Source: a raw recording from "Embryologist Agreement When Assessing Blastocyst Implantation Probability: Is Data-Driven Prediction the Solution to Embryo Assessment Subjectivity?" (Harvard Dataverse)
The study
Recordings of human IVF embryos, each in its own microwell, were graded for implantation probability by embryologists and by a model, to examine how far assessors agree. Grades and outcomes are not given with this movie. There are no treatment or control groups.

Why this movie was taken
It is one recording of the collection, not chosen for any event, and may be uneventful. It shows one living embryo in a round microwell of a time-lapse incubator (EmbryoScope-type, inferred). Grey is label-free transmitted light at one focal plane, with no fluorescent marker; the large ring is the wall of the well. There are 463 frames, about 15.0 min apart but slightly uneven, from 1.3 to 117.0 h on the instrument's clock (zero inferred to be insemination); frame 100 = 26.2 h, 200 = 51.2 h, 300 = 76.2 h, 400 = 101.2 h. Pixel size, insemination method and culture conditions are unknown; no stimulus is recorded. It comes from a compressed MP4, with corner labels blanked, shrunk to 360 px, one fixed contrast and no registration. Anything outside the focal plane may be missed, and abrupt whole-field changes of position, focus or brightness are probably from the instrument or dish handling.

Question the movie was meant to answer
How does this embryo's appearance change during culture, and when?

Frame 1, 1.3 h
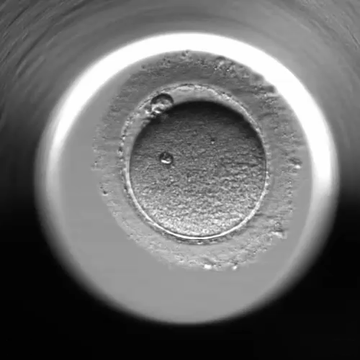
The embryo here is still a single cell: an egg about an hour after presumed insemination, with no pronuclei in view, so it is probably completing meiosis II. Its smooth, round membrane encloses evenly granular cytoplasm, rich in the organelles, mRNAs and proteins laid down during oocyte growth. A small refractile inclusion, probably lipid or lipofuscin-like material, lies in or over the cytoplasm.

Around the egg sits the zona pellucida, the thick glycoprotein coat that binds sperm and later holds the blastomeres together. The egg has drawn away from it on one side, opening a perivitelline space that holds a rounded body with smaller fragments beside it. This is most likely the first polar body, which would mean the egg reached metaphase II. Few if any cumulus cells remain on the zona, so the egg has been stripped, as is done before ICSI, though the method is unknown.

In normal human development, sperm-triggered calcium oscillations release the meiotic arrest, a second polar body leaves, and two pronuclei form and then break down before first cleavage at roughly a day. Maternal stores drive the early divisions; the embryonic genome takes over around the 4–8-cell stage, followed by compaction and blastocyst formation. The recording tests how far, and when, this egg gets. Fertilization is not yet shown.

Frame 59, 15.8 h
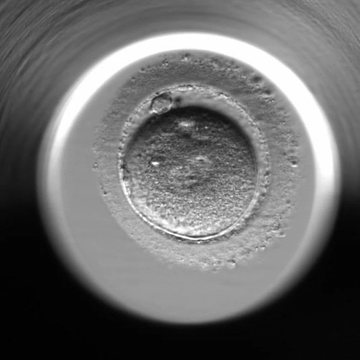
The egg has probably been activated and is reorganizing as a one-cell zygote, though fertilization is still not proven. Small pale spots appear near the cortex on the polar-body side from about 4.3 h. Separate, indistinct patches then form near the centre: one by 9.6 h, and two side by side from about 10.3–11 h. The timing and pairing of the central ones suit pronuclei that form around the maternal and paternal chromosomes and are drawn together by sperm-aster microtubules and dynein. No clear envelopes or nucleoli are resolved, so out-of-focus pronuclei or organelle-poor cytoplasm remain possible.

Between 2.3 and 2.8 h granular material bulges from the cell's flank, well away from the first polar body, and it stays there. In human eggs after ICSI the second polar body leaves at about 3.0 ± 1.2 h (PMC10794723), so the timing fits; its irregular shape also fits cortical blebbing or debris, and identity is unproven. The small dark body beside the first polar body from about 10.8 h comes too late to be the usual second one.

The cell draws in by about 5% in diameter by 7.3 h, widening the perivitelline space, then partly regains its size, as cortical actomyosin remodelling and fluid exchange could do. The refractile inclusion drifts away from the polar body over the same hours and later partly back, probably carried by cytoplasmic movement. No cleavage has occurred, as expected at this age.

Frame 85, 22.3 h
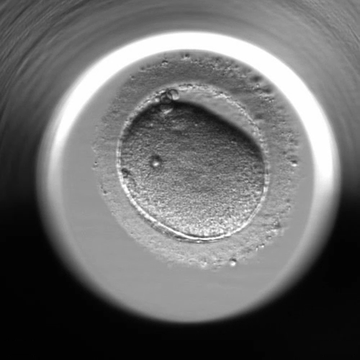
The zygote has entered its first mitosis and is now changing shape for cleavage. Between 16.8 and 20.1 h the two central patches become clearer abutting zones with dark spots, probably nucleolar precursor bodies, gathered mostly in one of them. This strengthens the earlier pronuclear reading and makes fertilization likely. The zones fade at 20.3 h and are gone by 20.6 h, leaving evenly fine-grained cytoplasm, while the inclusion stays in view, so a focus change is an unlikely cause. Rising CDK1–cyclin B activity has probably dismantled the nuclear envelopes within about half an hour, freeing the chromosomes for spindle assembly.

By 22.3 h the cell has elongated and flattened along the side facing the perivitelline space. Anaphase spindle elongation and an actomyosin ring beginning to contract on one side would produce this, although the chromosomes are not visible and no furrow has cut in yet.

The first polar body breaks into smaller vesicles between 18.6 and 19.8 h, probably by degeneration, which is common and need not harm the embryo.

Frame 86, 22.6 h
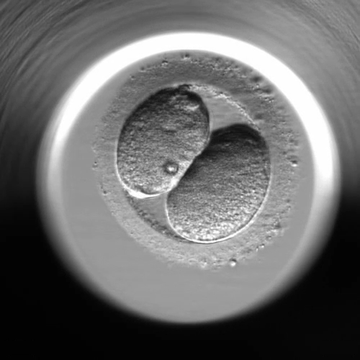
The zygote has completed the visible part of its first cleavage within about 15 minutes, becoming two blastomeres of roughly equal size with no obvious new fragments. Clefts now separate the cells on opposite sides, one of them at the flank that had flattened by 22.3 h, which supports reading that flattening as the start of furrowing. Spindle midzone and astral microtubules probably activated RhoA at the equator, and the actomyosin ring it drives pinched the cell while new membrane was added to the furrow. A thin intercellular bridge may persist, since abscission cannot be seen here.

One blastomere inherits the whole refractile inclusion, now close to the new boundary, probably carried there by cytoplasmic flow during cytokinesis. Both cells are elongated side by side, confined by the zona and probably not yet relaxed. No nuclei are resolved, so equal chromosome segregation is unproven. The polar body vesicles are largely lost from view, most likely displaced or hidden by the adjacent blastomere.

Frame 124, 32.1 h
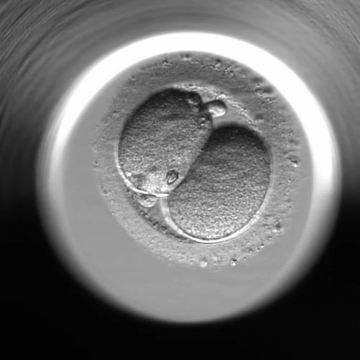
The two blastomeres have completed an interphase and are probably now entering their second mitosis. By 23.1–24.1 h they relax and press together along a broad contact, as cortical tension falls after cytokinesis and adhesion spreads. A pale, dark-spotted zone then appears near the centre of each cell, clearest from 25.8 to 30.6 h. These are most likely re-formed nuclei with nucleolar precursors, one visible per cell, which supports nuclear inheritance by both daughters but not correct chromosome number. DNA replication presumably occurs in this period.

Between 30.6 and about 31.1 h both zones vanish and the cytoplasm becomes evenly granular, much as before first cleavage. Near-synchronous CDK1-driven nuclear envelope breakdown fits best; the inclusion remains visible, making a focus change less likely. The boundary has also sharpened since 25.8 h, but neither cell has furrowed.

Small vesicles come back into view at the polar cleft by 23.1 h and stay close to it, so most are probably remnants of the fragmented first polar body. Another small body lies at the opposite cleft from about 24 h, near the flank where granular material appeared in the zygote. It could be that material displaced, or a cytoplasmic fragment.

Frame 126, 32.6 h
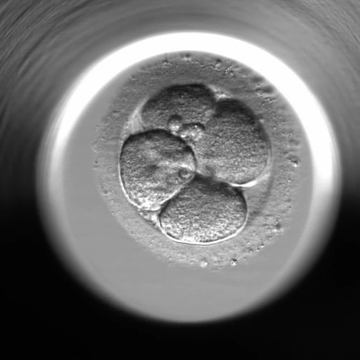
The embryo has gone from two to four blastomeres in about half an hour, with its two mother cells dividing slightly out of step. The inclusion-free cell leads, already cut by a furrow from its zona-facing flank at 32.4 h while its sister is still undivided; by 32.6 h the sister has split too. This confirms that both cells were in mitosis at 32.1 h, and a lag of about 15 minutes or less suggests their shared maternal cell-cycle machinery stayed closely timed.

Each actomyosin ring probably followed its own spindle, giving four daughters of broadly similar size, without net growth. All four are visible together, though depth and complete abscission are unresolved. The inclusion again passes whole to one daughter.

As the new cells shift and round up inside the zona, the small bodies at the polar edge end up over the inner junctions, probably pushed there. New fragments cannot be excluded. No nuclei are visible yet.

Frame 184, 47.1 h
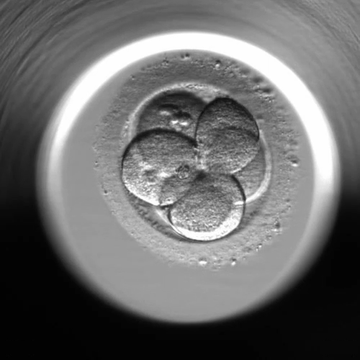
The embryo has spent a long interphase at four cells and is now probably in its third round of cleavage. From 35.1 to 44.6 h the blastomeres hold their number and size. The cell bearing the polar-edge bodies settles to a different depth, suggesting roughly tetrahedral packing. A faint dark-spotted zone in one inclusion-free cell is probably a re-formed nucleus. DNA replication presumably fills this period, and in other human embryos major genome activation begins around this stage; neither is visible here.

Between 44.6 and 47.1 h, two inclusion-free cells give way to smaller, rounder ones with overlapping outlines and additional cell margins behind them. Division of both, mostly in depth, fits best and would give about six blastomeres, though no furrow was caught and the count is uncertain. The inclusion-bearing cell and the cell under the polar-edge bodies look undivided, so the earlier close synchrony is probably loosening, as is common at this stage.

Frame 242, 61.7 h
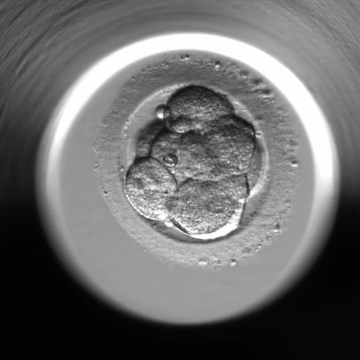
The embryo has finished its third round of cleavage and, after a long pause, its blastomeres are starting to adhere more closely. By 49.6 h the inclusion-bearing cell has given way to two smaller overlapping cells, one keeping the inclusion. The cell under the polar-edge bodies is also replaced by a smaller one, with another cell probably deeper beside it. With the earlier divisions this gives about eight blastomeres, though overlap makes the count uncertain.

The arrangement then barely changes until about 56.9 h, probably an interphase of DNA replication and growing embryonic transcription. From 59.1 to 61.7 h the central cells spread against each other, closing the gap between them and blurring their boundaries, while two peripheral cells stay rounded. E-cadherin adhesion with actomyosin tension at free surfaces, as in compaction, probably drives this. It is early and partial, since full human compaction usually comes nearer 80 h or later, and new divisions or shifts in depth could contribute.

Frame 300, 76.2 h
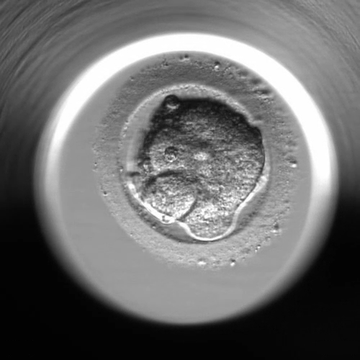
The embryo is compacting into a morula while its cells start a fourth round of cleavage, so cells keep rounding out of the mass. From 61.7 to 66.4 h the blastomeres flatten against one another and their boundaries fade, while the peripheral cells keep bulging; this supports reading the earlier spreading as the start of compaction. From 68.7 h a rounded cell stands out at one flank and becomes smaller and more separate by 69.7 h, as a dividing cell would. Beside it a large cell rounds free of its neighbours by 70.2 h. A cleft cuts into it at 70.4 h, and by 70.7 h two smaller cells lie in its place, so one division is visible. Mitotic cells reduce their adhesion and stiffen their cortex, which explains the temporary escape; by 71.4 h these outlines have largely blended back.

By 73.7 h most of the embryo shares one smooth contour, with small lobes left near the polar-edge body. These are no longer distinct at 76.2 h, but a round cell and a neighbouring lobe now protrude on the opposite side. E-cadherin contacts and cortical actomyosin probably pull most cells together, while dividing or weakly adherent ones slip out; lasting exclusion is not yet shown. Cells can no longer be counted, and no blastocoel is evident.

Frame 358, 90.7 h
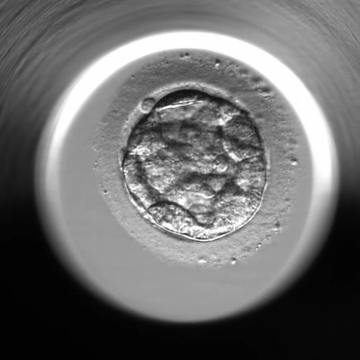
The embryo finishes compacting and then begins to cavitate, moving from morula to probable early blastocyst. The round cell protruding at 76.2 h is largely drawn into the mass by 78.7 h, and by 80.9 h nearly all cells share one contour, so its escape was temporary. From 81.7 h lobes bulge again, and by 82.2 h several small cells stand out along one side, some with sharp outlines. Another round of cell division, with mitotic rounding, would fit best, though brief cortical relaxation is possible; they are mostly reabsorbed by 84.9–85.9 h.

By 88.2 h pale spaces and clefts open between the cells. By 90.7 h they are larger, cell margins show around them, and the embryo has swollen to nearly fill the perivitelline space. Fluid accumulation fits better than a focus change because the whole embryo enlarges. In mammalian embryos, tight junctions seal the outer cells while Na⁺/K⁺-ATPase drives water inward, and small lumens merge into the blastocoel. The outer cells are probably becoming trophectoderm, but no inner cell mass is identifiable. One small body remains outside the embryo, against the zona.

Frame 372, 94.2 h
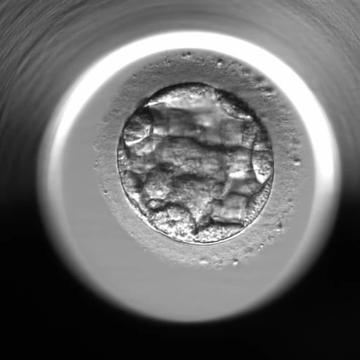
The embryo is now clearly a cavitating blastocyst, pumping in fluid faster than it leaks out. It widens by roughly a tenth and closes the remaining perivitelline space. The small body against the zona is lost from view by about 92.5 h, probably squeezed flat or displaced. The zona's outer edge hardly moves, so the embryo is still filling its coat rather than stretching it.

Fluid collects first beneath the outer cells at the former polar-body side, where a pale space is distinct by 92.0 h and broadens by 93.0 h. A second space opens near the opposite flank by 93.7–94.2 h, leaving cells spanning the interior between them. These look like separate lumens that have not visibly merged, although they may connect out of focus.

Some outer cells are flattening into thin crescents, probably trophectoderm stretched by luminal pressure, while others still bulge inward. The central cells may include the future inner cell mass, but position alone cannot show their fate.

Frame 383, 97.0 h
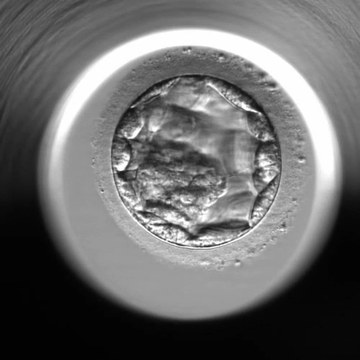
The blastocyst merges its separate fluid spaces into one dominant blastocoel and gathers its inner cells to one side. Until 96.0 h a band of cells still spans the interior between the two lumens. At 96.5 h the band has come away from the flank opposite the main cell mass, and by 97.0 h a broad channel joins the spaces there, with only fine strands left. Continued fluid pumping probably pulled weak contacts apart, while adhesion and contractility drew the cells back together. In mouse embryos, pressurized fluid also opens cell contacts and small lumens coarsen into one.

The retained cluster is now the best candidate for the inner cell mass, though identity is unproven. Several outer cells flatten into thin crescents, probably trophectoderm under luminal pressure; others still bulge inward.

The embryo widens by nearly another tenth. The zona thins, its inner edge moving outward more than its outer edge, so the embryo has passed from filling its coat to stretching it. No hatching is visible.

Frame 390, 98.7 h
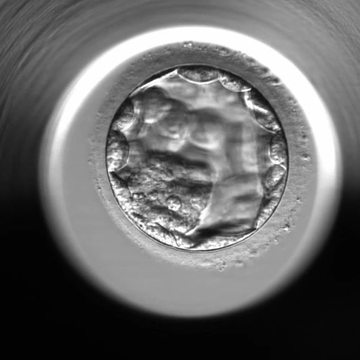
The blastocyst keeps pumping fluid into its single blastocoel while at least one cell of its wall probably divides. The embryo widens by about 7%, steadily rather than in a jump, and the zona thins further, with its inner edge advancing more than its outer edge. The outer layer must therefore hold pressure while it stretches.

Out of focus, a cell lying across the cavity's face forms one elongated mass at 98.0 h, then two rounded lobes separated by a cleft at 98.2 h, which persist. Cytokinesis of a trophectoderm cell fits this speed best, though two neighbours drawing apart is possible. Other outer cells bulge into the lumen, so flattening remains uneven.

The inner-cell-mass candidate draws in its free edge and settles more broadly against the wall, probably through adhesion and cortical tension; a fine strand still reaches the opposite wall. A round body becomes distinct in or over it from 97.5 h: perhaps the old inclusion, a vacuole or an apoptotic remnant. No hatching is visible.

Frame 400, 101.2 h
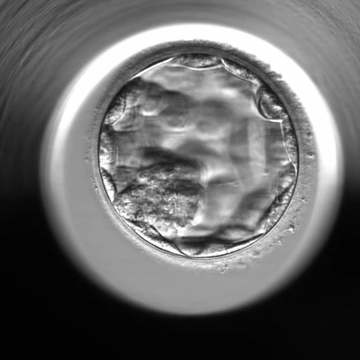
The blastocyst is expanding steadily, its wall stretching thinner as fluid keeps entering the blastocoel. The embryo widens by about 10%, which would mean roughly a third more volume if it stays near spherical. The zona's outer edge barely moves while the coat thins markedly, so pressure is still compressing and stretching it without visible hatching.

Several trophectoderm cells that bulged inward along both flanks now spread into long, thin profiles, as tension on sealed junctions and cortical actomyosin would produce. One cell resists: between 100.7 and 101.2 h it rounds into the lumen beside a thinned neighbour, perhaps for mitosis, though no furrow is seen. The two out-of-focus lobes persist but blur and broaden, consistent with daughters respreading or moving out of focus.

The inner-cell-mass candidate narrows and becomes a more compact mound, probably through adhesion and contractility. A fine strand still runs from it across the cavity. The round body, visible until 100.7 h, is no longer distinct, so a depth shift or its breakdown remains possible.

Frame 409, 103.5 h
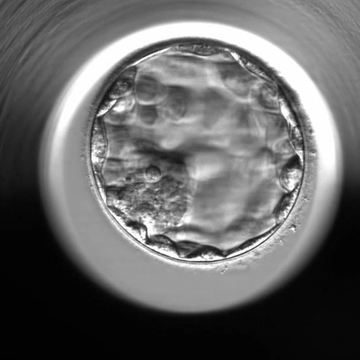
The blastocyst keeps expanding while its trophectoderm takes up the strain unevenly, some cells stretching and others rounding. The embryo widens by another 7% or so and the zona thins to a narrow rim without visible hatching, so pumping still outpaces leakage.

The cell rounded at 101.2 h flattens between 101.5 and 102.2 h with no visible daughters. Farther along the same flank another cell is already rounded by 101.5 h and stays so to 103.5 h, which is long for mitosis alone, so slow or weakened adhesion may contribute. On the candidate's side of the cavity, an out-of-focus rounded cell is joined by a second at 102.2–102.5 h; cytokinesis fits, though a neighbour moving into focus is possible. The wall beneath the inner-cell-mass candidate becomes more scalloped. Successive mitoses could explain some of this and would supply cells for the growing surface, but no furrow is caught.

The fine strand across the cavity fades after 101.5 h and is gone by 102.5 h, probably broken by expansion.

The inner-cell-mass candidate briefly shows lobed cell outlines near 102.0 h. The round body, or a similar one, reappears by 102.7 h and lies at the cluster's free edge by 103.5 h, favouring an earlier depth shift over breakdown. It could be an apoptotic body or a vacuole.

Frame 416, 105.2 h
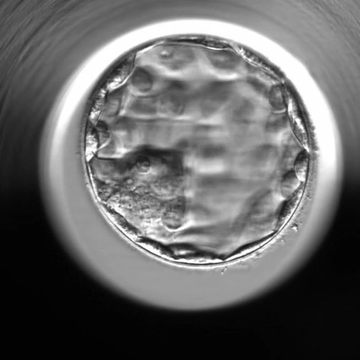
The blastocyst is adding wall cells while it expands, and one trophectoderm division is now fairly convincing. On the flank opposite the inner-cell-mass candidate, a single cell, rounded since 101.5 h, stays so until 104.0 h. At 104.2 h it becomes two unequal outlines, and by 104.5 h two smaller bodies lie side by side in its place, where they remain at 105.2 h. Rounding followed by cytokinesis fits best, strengthening the earlier suggestion of successive mitoses, although the furrow itself falls between frames and the long rounded phase is unusual.

On the candidate's side, a thick wall cell bulges further at 104.0–104.2 h. A second rounded body appears against it at 104.5 h and persists at 105.2 h; this is probably another division, or overlap with a neighbour.

The embryo widens by roughly 5%, with only a narrow zona rim and no visible hatching, so the seal holds despite these shape changes. Scalloping beneath the candidate flattens as those cells stretch. Rounded outlines emerge along the candidate's free edge, perhaps from cell rearrangement or a depth shift. The round body persists there, blurring by 105.2 h.

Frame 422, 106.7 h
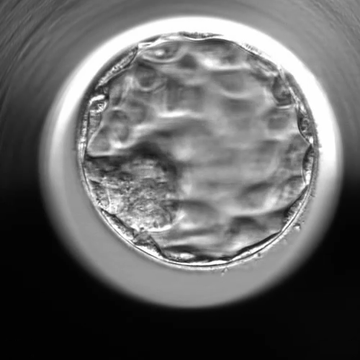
The blastocyst is still renewing its wall by division while it expands, now more slowly: it widens by only about 3–5%, and the narrow zona rim shows no visible breach. The paired cells on the flank opposite the inner-cell-mass candidate flatten back into the wall by 106.7 h, and the two-lobed profile near the candidate loses its bulge from about 106.2 h. Such respreading is expected of daughters regaining adhesion after mitosis, supporting the earlier division readings.

Just above the candidate, an out-of-focus oval cell seen until 106.0 h gives way to two rounded bodies by 106.5 h, probably another trophectoderm cytokinesis. Farther along that flank, a granular wall cell rounds up from 106.0 h and contains small refractile bodies by 106.7 h; mitosis or early blebbing death are both possible.

The candidate's free edge draws into a smoother dome, consistent with adhesion and cortical tension. Its round body fades after 105.7 h, probably by moving out of focus.

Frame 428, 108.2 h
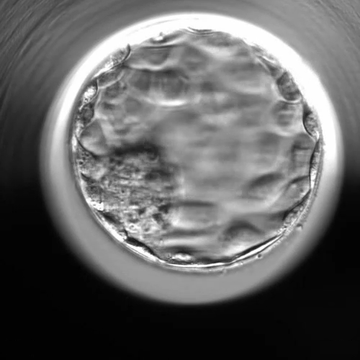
The blastocyst keeps expanding at about the recent pace, widening by roughly 4%, while its wall and inner-cell-mass candidate rearrange. The zona is a very thin rim with no visible breach, so the trophectoderm seal still holds the fluid in.

The granular wall cell with refractile bodies does not break apart. A second body emerges beside it at 107.0–107.2 h, the two lie side by side at 107.5 h, and both flatten back by 108.2 h, with the refractile material in only one. This weakens the early-death reading and favours cytokinesis, though a neighbour moving into focus is possible. The two rounded bodies above the candidate also lose their separate outlines by 107.5 h, consistent with respreading daughters. The wedge-shaped cell between them and the candidate swells into a rounder profile from 107.7 h, perhaps for mitosis.

The candidate's smooth dome does not last. A round body appears at its edge at 107.2 h and is gone by 107.5 h; by 108.2 h that edge is irregular and vesicular. Cell rearrangement, apoptotic debris or a depth shift could explain this.

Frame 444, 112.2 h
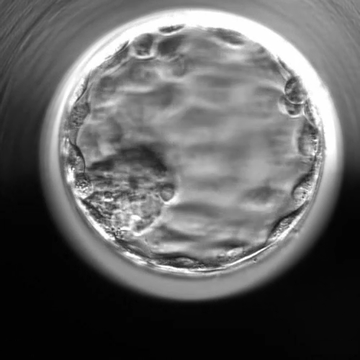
The blastocyst loses a little fluid in a shallow contraction, then pumps itself past its former size. It holds steady until about 109.7 h, draws in by roughly 3–5% in width by 110.2 h, regains the lost ground by about 111.2 h, and is some 4–5% wider than at 108.2 h by 112.2 h. A shrink within half an hour followed by gradual refilling suggests a brief leak rather than a focus shift. Human blastocyst contractions are attributed to fluid leaving through weak tight junctions (PMC6993166). The rim outside the cells looks thicker while they are drawn in, as the coat recoils or a gap opens beneath it. No breach is visible.

The inner-cell-mass candidate is a smooth dome at 109.5 h, loosens during the contraction with a small body at its free edge, and is rounded again at 112.2 h. Relief of luminal pressure and changing cortical tension could both contribute. A sharply outlined body now at its edge may be a vacuole or apoptotic remnant.

The wedge-shaped cell beside the candidate loses its rounded profile without visible daughters. Elsewhere in the wall, one oval cell that darkens and rounds at 111.7–112.0 h is two rounded bodies at 112.2 h, probably cytokinesis. On the flank opposite the candidate, two trophectoderm cells bulge together throughout and overlap by 112.2 h; such persistence suggests poor adhesion rather than slow daughters.

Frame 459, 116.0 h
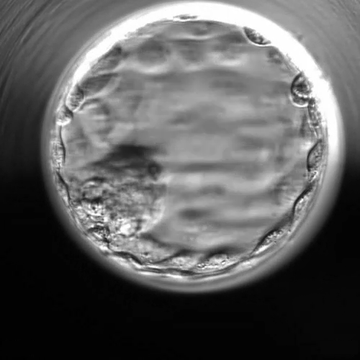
The blastocyst contracts slightly a second time and then resumes expansion. It widens until 113.2 h, draws in by roughly 3–4% by 113.7 h, and recovers by about 115.0 h, ending some 5–7% wider than at 112.2 h. The lower wall scallops from 113.5 h because its cells bulge inward as luminal pressure drops. The step is quick and the refilling slow, which again suggests a brief leak. The zona is barely distinguishable from the wall and shows no visible breach.

At the moment of this contraction, a large oval wall cell on the flank opposite the inner-cell-mass candidate is replaced by two rounded cells at 113.5 h, probably its daughters; one has flattened by about 115.0–115.5 h and the other stays a low bulge. A dividing cell could loosen the seal, but the coincidence is a single case.

The two older bulging cells beside them do not respread. From about 114.5 h they form one compact, dark-edged body with internal vesicle-like structure, which favours poor adhesion or early death. Above the candidate, a granular wall cell present until 115.7 h is replaced by two small rounded bodies at 116.0 h, probably another cytokinesis.

The candidate stays a cohesive mound, with vesicular or rounded profiles more prominent at its base from 114.0 h; cell rearrangement, debris or a depth shift could explain them.

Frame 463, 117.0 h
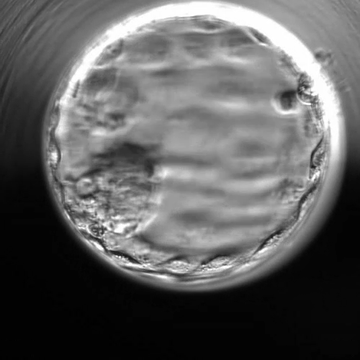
The embryo ends the recording as an expanded blastocyst with a cohesive inner-cell-mass candidate, still widening by about 2% over this last hour. Growth is a little slower than in the hour before, so pumping still exceeds leakage, though by less.

The two small bodies above the candidate flatten into the wall by 116.5–117.0 h, as respreading daughters would, supporting the cytokinesis reading. Nearby, an out-of-focus oval cell becomes an irregular granular patch from 116.7 h; division, blebbing or a depth shift could explain it. A bulging trophectoderm cell on the upper opposite flank also thins.

The persistent compact body on that flank does not respread. A second, round body emerges on its luminal side from 116.5 h and is distinct by 117.0 h, perhaps an extruded cell or bleb, or a neighbour entering focus. Granular material also becomes clearer outside the zona nearby; debris is likelier than hatching, since no wall cell visibly passes through the coat.

Small round, vesicular bodies sharpen at the candidate's base and side, possibly apoptotic remnants. Viability and implantation potential remain unproven.

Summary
Starting as one large cell, this embryo uses maternal stores to subdivide, then makes a sealed epithelium that pumps fluid. Likely pronuclei appear at about 10–11 h and vanish between 20.1 and 20.6 h. Cleavage gives two cells at 22.6 h and four at 32.6 h, then probably about eight by 49.6 h, with little net growth. From 59–62 h adhesion and cortical tension probably draw the cells together. Compaction is uneven because cells keep rounding out, one visibly dividing at 70.2–70.7 h, and are reabsorbed until about 86 h. Fluid spaces open at 88–91 h and join into one dominant blastocoel at 96.5–97.0 h, leaving a cohesive inner-cell-mass candidate on one side. The outer cells, probably trophectoderm, stretch while some round up and apparently divide. Between 94.2 and 117.0 h the embryo widens about 1.7-fold, roughly a fivefold volume increase if near spherical. Two shallow contractions, at 109.7–110.2 and 113.2–113.7 h, interrupt this growth and are each followed by refilling. No hatching is seen.

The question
The movie answers clearly for the main sequence: single cell (1.3 h), two cells (22.6 h), four cells (32.6 h), compaction (59–86 h), cavitation (88–94 h), one dominant cavity (97.0 h), and expanded blastocyst (105.2 and 117.0 h). The largest late changes are cavity formation, expansion and zona thinning. It answers only partly for fertilization (blurred pronuclei, 11–20 h, and a possible second polar body at 2.3–2.8 h), the third cleavage round (about 46–49 h, overlapping cells) and late wall divisions, where furrows were mostly missed. It cannot show chromosome number, confirmed cell fate or implantation potential. One embryo without a stated grade or outcome cannot address assessor agreement.

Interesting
1. The zona seems to lose volume, beyond thinning by stretch. From 94.2 to 105.2 h its inner edge advances far more than its outer edge, so estimated shell volume falls by more than half. Embryonic proteases or water squeezed from the gel could explain this. The rim looks thicker again during the 110.2 h contraction, which would favour water and elastic recoil, although a gap under the coat could look the same. Moderately sure of the loss; the focal plane may mislead. Test with focal stacks, protease inhibitors and artificial inflation.

2. Two fluid spaces become one as a cell band detaches (96.0–97.0 h), and the retained cells form the inner-cell-mass candidate. Lumen merging might help set its position. Fairly sure of the merging, unsure of the link. Test with three-dimensional membrane imaging, fluid-pump inhibition and NANOG/GATA3 staining.

3. The second contraction (113.2–113.7 h) comes just as a wall cell apparently divides, next to two wall cells that have bulged inward since about 105 h and later form one compact body. Division or failing adhesion there might briefly open the seal. Fairly sure of the contraction, low confidence in the cause. Test with live DNA, tight-junction and caspase reporters, a leak tracer, and many embryos to see whether contractions follow divisions.

